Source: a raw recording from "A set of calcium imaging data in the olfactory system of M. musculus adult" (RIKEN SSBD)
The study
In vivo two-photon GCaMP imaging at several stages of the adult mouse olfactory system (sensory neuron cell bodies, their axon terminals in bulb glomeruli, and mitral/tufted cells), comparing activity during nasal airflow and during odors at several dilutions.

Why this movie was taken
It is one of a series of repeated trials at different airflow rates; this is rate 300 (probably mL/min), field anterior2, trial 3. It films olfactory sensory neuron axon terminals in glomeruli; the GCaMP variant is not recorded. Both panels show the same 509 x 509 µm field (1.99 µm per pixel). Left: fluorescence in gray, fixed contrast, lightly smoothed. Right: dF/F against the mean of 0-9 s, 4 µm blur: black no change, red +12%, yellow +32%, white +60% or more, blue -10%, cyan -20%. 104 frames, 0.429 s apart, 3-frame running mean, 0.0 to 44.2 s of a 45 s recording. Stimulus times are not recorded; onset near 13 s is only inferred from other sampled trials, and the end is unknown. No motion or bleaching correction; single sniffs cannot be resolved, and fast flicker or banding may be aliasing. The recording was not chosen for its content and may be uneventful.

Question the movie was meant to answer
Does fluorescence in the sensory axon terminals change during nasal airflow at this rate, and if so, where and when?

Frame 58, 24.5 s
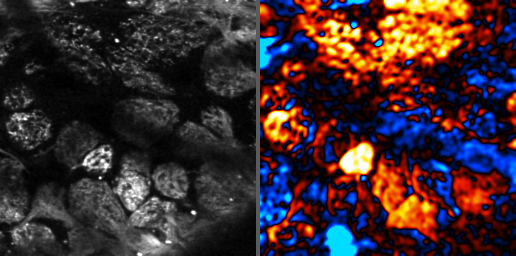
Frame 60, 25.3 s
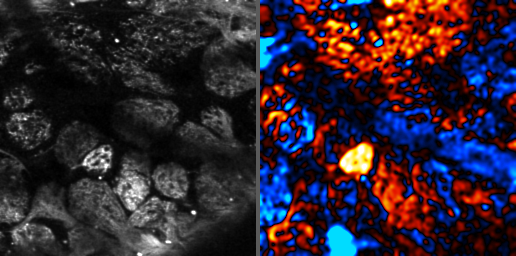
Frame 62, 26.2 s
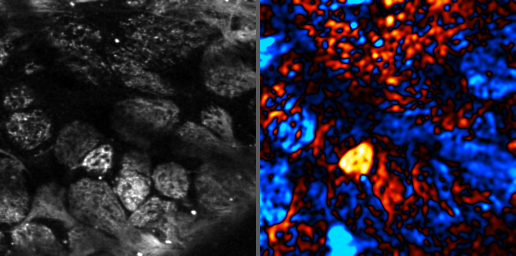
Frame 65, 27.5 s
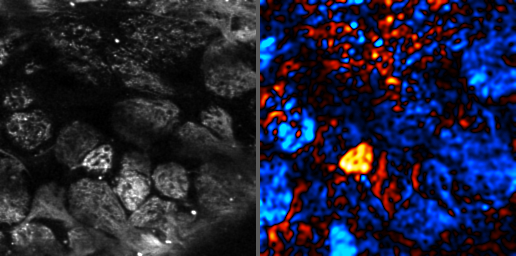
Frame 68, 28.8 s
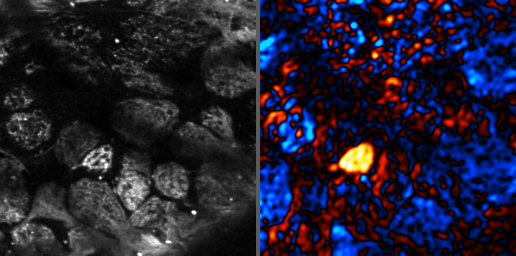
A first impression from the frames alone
One glomerulus stays active about 20 s after the shared offset while all other responders recover. Seen: from about 24 s every strong responder falls to near baseline within 2-3 s. This one loses part of its rise, then holds a raised signal across its whole outline (about 30-35% until 38 s), drops faster between 38.2 and 39.5 s, and is still about 14% at 44.2 s. Established: GCaMP decay and calcium extrusion usually take up to a few seconds. Neighbours in the same field, which recover quickly, act as an internal control for the indicator. Inference: there is a fast component tied to airflow and a separate persistent one. Sustained firing of one receptor population could come from a high-affinity trace odor retained in mucus, slow receptor-cell deactivation, or an odor source released by the flow. According to the summary, it recurs in the other trials at this rate.

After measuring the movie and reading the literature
One glomerulus keeps its calcium signal after airflow
In one field of one mouse, when nasal airflow apparently stops, one small smell-input glomerulus kept about half of its calcium signal 6-12 seconds later, and some of it to the end of the recording, in 4 of 4 trials at the highest flow tested, while the other strong responders returned to or below baseline; why it does so is untested.

The tests that would settle the cause (filtered air, sensory-cell imaging, brief axon stimulation, a stimulus record) cannot be run on these files. What can be counted is the time course.

In this field of olfactory sensory axon terminals, several glomeruli brighten at about 13.5 s and fall together near 24 s, presumably when nasal airflow stops. One small, coarsely meshed glomerulus loses about half of its rise with them and keeps the remainder: +95% at 20-23 s, +48% at 30 s, +46% at 38 s, +24% at 43.5 s. Across the four rate-300 trials it is above baseline at 30-36 s in 4 of 4, while 0 of 22 other segmented responder regions are. These are repeated views of a few glomeruli in one animal, so the claim covers this glomerulus only.

Imaging does not produce it. Drift is below half a pixel, a neighbouring bright spot does not rise, unsaturated pixels agree, and the late image is a scaled copy of the baseline mesh. The 1.3 s running mean cannot create a 20 s signal, though it limits how precisely the fast phase is known.

At lower flow the effect is uncertain. At 200 it depends on the outline used (5.3 or 1.1 baseline SDs), and at 50 the signal falls almost to baseline and later rises again.

What sustains it? Slow indicator kinetics in general are excluded by the neighbours and by this glomerulus's own fast phase. Continued firing is my preferred reading, at about 55%. The main support is a re-rise in trial 2 of 0.186 after removing common fluctuations, against at most 0.099 in other glomeruli. But this is clear in only 1 of 4 trials, the glomerulus also fluctuates before airflow, and a slow exponential of 14-30 s describes the broad decay. Slow calcium clearance peculiar to these axons therefore stays at about 30%. Whether firing would come from a trace odor, ambient odor or slow receptor-cell shut-off is untested. Slow activation apart from the 13 s event does occur: another glomerulus turns on at 28 s in the rate-50 movie. Carry-over between trials is suggested by trial 4's raised start but contradicted by trial 3's normal one.

The nearest opened precedent is the 'prolonged' class of Drosophila sensory-axon responses; long post-odor states are known in mouse mitral/tufted dendrites. What remains new is a mouse glomerulus outlasting nominally odorless airflow. The probable source paper and a mouse 'afterimage' paper could not be opened, and either may already contain it.

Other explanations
1) Slow calcium clearance or stored-calcium release specific to these axons, ~30%. For: one axon population, repeats, whole outline, slow exponential of 14-30 s. Against: simultaneous fast phase, one clear re-rise (300_2). Not excluded.
2) Trace odor retained after flow, or ambient odor, ~30%. For: receptor-specific; in 50_2 a different glomerulus (x226 y68) turns on slowly from 28 s to about +66% at 36 s and the target re-rises with it, so slow activation apart from the 13 s event happens here (1 of 6 movies). Against: no odor measured; in rate-300 trials the target is locked to the 13 s onset.
3) Slow receptor-cell deactivation or flow-triggered intrinsic firing, ~25%. For: one receptor population, repeats. Against: equally expected of odor; not clear at 200 or 50.
4) Continued weak airflow or changed nasal patency, ~5-10%. Against: 0 of 22 other responder regions stay up.
5) Focus, drift, saturation, neuropil, bleaching or display, <5%: see a check. The 3-frame running mean (1.3 s) cannot make a 20 s signal, but it limits the fast constants (0.3-1.4 s), which should be read only as 'fast'. The other glomeruli's slight negative values (undershoot or bleaching) exaggerate the contrast without creating the rise.
CARRY-OVER between trials: weak. 300_4 alone starts high (0.339, falling to 0.291 before onset; others 0.234-0.259), but 300_3 starts at 0.241 although 300_2 ended at 0.332, and 300_4 starts above the end of 300_3 (0.299), so decay alone cannot explain it. Trial order and intervals are unknown.

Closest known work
Nearest opened: PMC5960692 (passages), Drosophila receptor-neuron axons classed on, off or 'prolonged' after 10 s odors. Same: sensory-axon calcium in some glomeruli outlasts a roughly 10 s stimulus. Differs: fly, defined odors. Left as new: a mouse glomerulus, nominally odorless airflow, repeat trials with neighbours as controls.
PMC13066794 (opened): mouse bulb activity odor-specific for ~50 s after odor; differs: mitral/tufted dendrites, mostly inverted patterns.
PMC13116878 (opened): glomerulus-specific basal activity driven partly by airflow and a little by ambient odor; no post-airflow time course.
PMC8369031 (opened): review; response termination depends on cAMP hydrolysis and calcium removal.
PMC3632605 (opened): cites delayed response offset in OMP-null sensory neurons; would be expected to affect all glomeruli.
PMC9352350 (opened): picomolar-sensitive, selective glomeruli; makes a trace odor plausible.
PMC3027679 (opened) airflow affects rat bulb activity; PMC6768483 (opened) pressure effects on glomeruli; no long after-response in passages seen.
Patterson, Lagier and Carleton 2013, PMC3761593: not available, title only ('persist as an odor afterimage'); may be the nearest mouse precedent.

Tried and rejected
Rejected as causes: motion or focus, saturation, neuropil bleed. Tried and failed: breathing-like ripple as proof of firing; it is not consistently larger late and part is shared with other glomeruli (high-pass r 0.33-0.61 in the main movie). Weakened on recheck: re-rise as a general feature (clear in 1 of 4 trials); persistence at rate 200 (outline-dependent); carry-over between trials. Discarded: the common-mode coefficient in a check stayed at its starting value (single-precision input); refitted in a check. Two-exponential fits leave structured residuals in the target, so time constants are descriptive.

